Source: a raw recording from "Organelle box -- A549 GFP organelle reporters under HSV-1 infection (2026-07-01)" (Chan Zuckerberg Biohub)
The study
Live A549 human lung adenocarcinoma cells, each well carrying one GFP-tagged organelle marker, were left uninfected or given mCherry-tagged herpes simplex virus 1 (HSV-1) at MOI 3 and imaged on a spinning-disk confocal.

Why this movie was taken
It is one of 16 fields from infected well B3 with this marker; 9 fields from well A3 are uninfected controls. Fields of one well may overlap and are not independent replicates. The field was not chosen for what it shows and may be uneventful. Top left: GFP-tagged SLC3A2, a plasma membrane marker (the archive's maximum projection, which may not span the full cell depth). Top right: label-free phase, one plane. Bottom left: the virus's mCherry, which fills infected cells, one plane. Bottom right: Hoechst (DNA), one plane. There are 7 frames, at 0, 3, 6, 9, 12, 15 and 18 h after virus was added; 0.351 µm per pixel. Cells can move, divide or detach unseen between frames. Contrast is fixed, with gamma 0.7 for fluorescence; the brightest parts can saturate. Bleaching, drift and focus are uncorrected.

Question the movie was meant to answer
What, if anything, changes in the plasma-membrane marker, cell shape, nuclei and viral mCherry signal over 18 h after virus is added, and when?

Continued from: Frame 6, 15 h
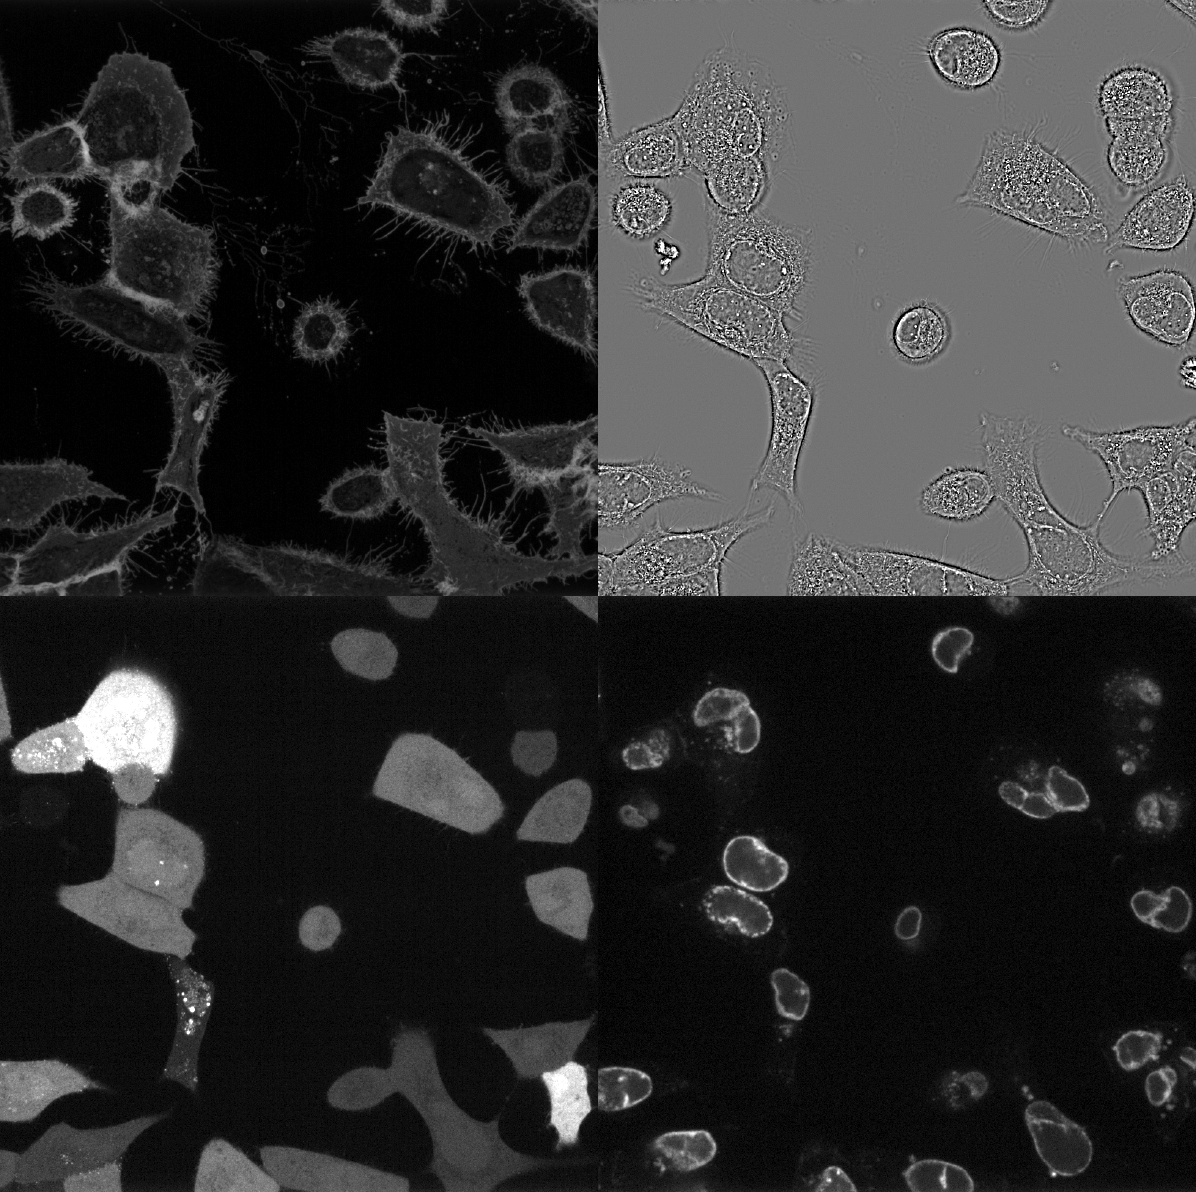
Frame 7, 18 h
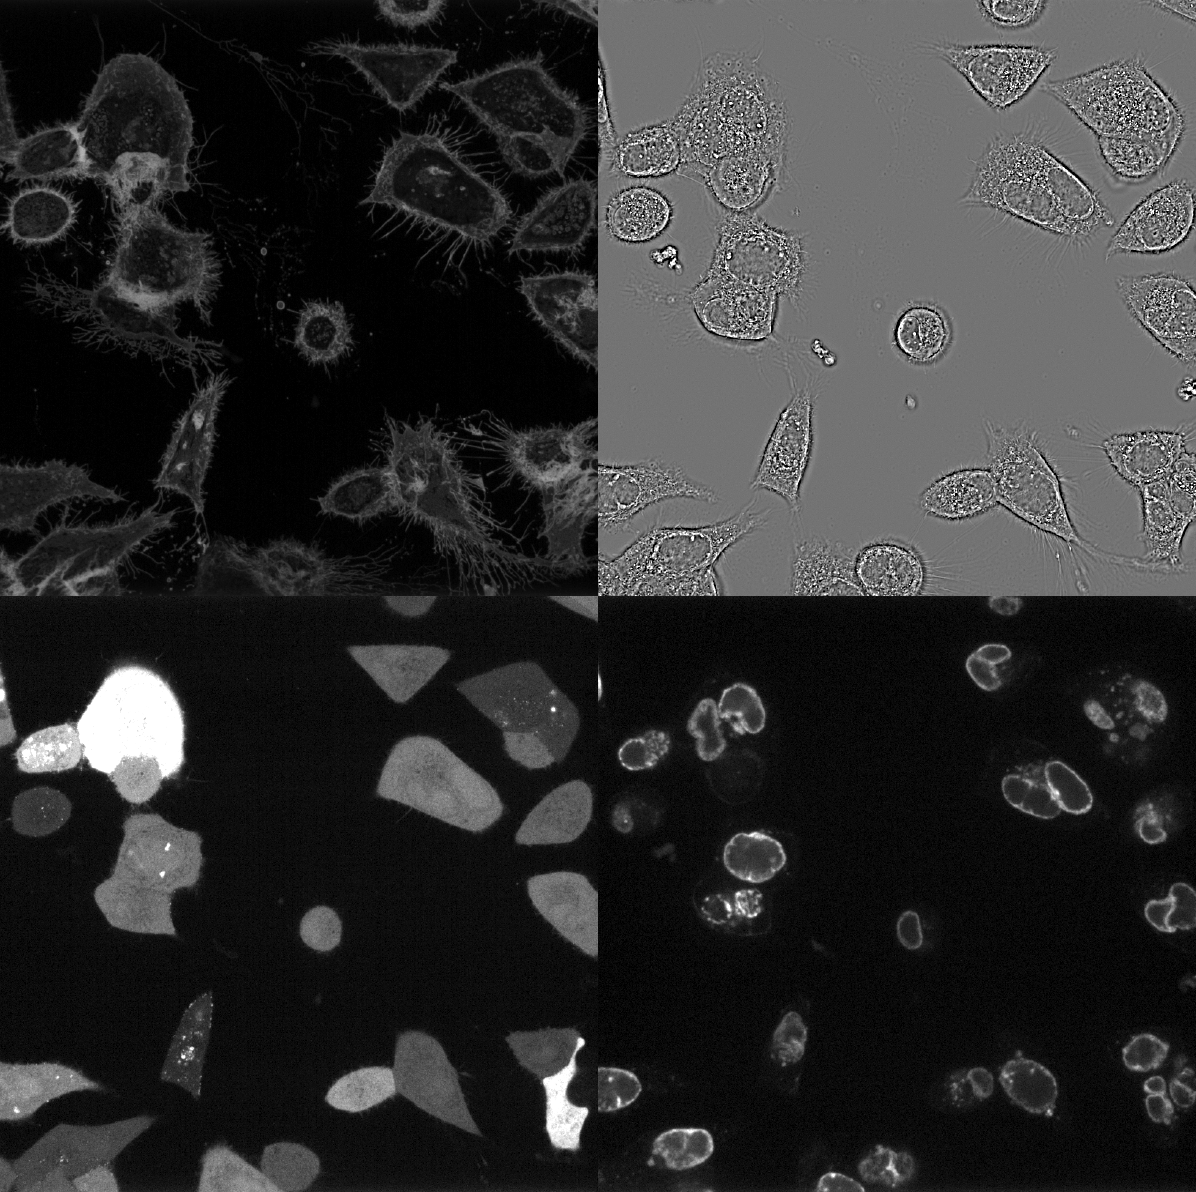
Nearly every visible cell now expresses viral mCherry, and some that had expressed it for hours are contracting again. The early pair's mCherry has stopped rising. Its elongated cell has pulled in, leaving a field of SLC3A2-coated fibres, and its beaded chromatin rim has collapsed into bright clumps. That probably marks late nuclear damage, though death isn't shown. The flat lower-right cell narrows over similar fibres, and a spread cell at the bottom edge has rounded with a lobed nucleus.

Other cells move the opposite way: the topmost round cell has spread further, and the late starter at the upper right has respread as its mCherry rises. Contraction therefore comes and goes, without one fixed stage. The late starter holds several small DNA bodies beside its main nuclei, consistent with the faulty division suspected there earlier.

The oval cell is now brighter than its flat neighbour, so they were not sharing cytoplasm, which argues against fusion.

SLC3A2 still lines the surface, but over cell-covered area its mean signal is about 45% below 0 h, whereas uninfected cells hold theirs, so bleaching doesn't explain the loss. Internal SLC3A2 patches persist in the angular cell and brighten in another right-edge cell and the narrowing one, and rings still fill the ringed cell. Virus-altered trafficking, endocytosis or reduced supply could cause this; membrane folds could add to the patches, since uninfected cells show some too.

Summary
HSV-1 delivers its DNA to the nucleus, where viral transcription and replication rebuild the host cell's interior; mCherry reports viral gene expression. At 0 h, A549 cells were spread, coated with SLC3A2 and mCherry-negative. By 3 h some had contracted, and by 6 h most had narrowed or rounded, leaving SLC3A2-coated retraction fibres, probably as adhesions yielded to actomyosin tension; cell cover fell from 64% of the field at 0 h to 36% at 9 h. Faint mCherry appeared in at least five cells at 6 h, rose steeply by 9 h, reached most cells by 12 h and nearly all by 18 h. Chromatin formed a ring or crescents in a few nuclei at 6 h, thin rims in several at 9 h, and rims in most visible nuclei by 15 h, probably because replication compartments pushed it outward, as described in other cells (PMC6832731). Cells respread and contracted again at different times. By 18 h one early expresser had pulled in and its chromatin had clumped, but its death was not shown.

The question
The movie answers most of it when set beside three uninfected fields. Shape changes first (3–6 h), mCherry becomes detectable at 6 h and climbs through 18 h, and chromatin moves to the nuclear edge from 6 h, most clearly at 9–15 h. Uninfected cells stay mCherry-negative, keep textured nuclei, divide and spread to cover more of the field, so the sustained retreat and rim chromatin belong to the infected well; rounding of any single cell at 3 h remains uncertain. SLC3A2 keeps outlining cells and retraction fibres, but its mean signal over cell-covered area falls by about 45%, and by about half in two other infected fields, while uninfected cells hold theirs. Bleaching therefore doesn't explain it; lost protein, reduced supply and changed cell thickness could. SLC3A2-edged rings in some cells from 12 h were not found in the uninfected fields, though irregular bright patches were. One well of each kind and 3 h gaps limit cause and exact order.

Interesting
1. Early expression does not predict final output. The early pair slows after 12 h and stops rising by 18 h, while the big upper cell, also faint at 6 h, saturates. Host shutoff or cell state might limit synthesis. The difference is clear, its cause is not; single-cell tracking with viral genome counts and bleaching controls would test it.

2. The small cell below the pair keeps weak diffuse mCherry from 9 h, with bright clusters that lie near internal SLC3A2 from 12 h. It may send reporter and surface protein to endolysosomes. Its chromatin is nevertheless a rim by 12 h, so infection of its nucleus was probably not blocked. Confidence is low, since the projection and single plane don't establish colocalisation; LAMP1 staining, bafilomycin and matched z-stacks would help.

3. Two neighbours separated by SLC3A2 at 9 h, with mCherry differing about threefold, share one angular outline and nearly equal mCherry at 12 h, and show several nuclear profiles by 15 h. Viral glycoproteins may have fused them. Confidence is moderate, because overlap or an unseen departure remains possible; faster imaging, mixed cytoplasmic labels and a gB-null virus would test it.

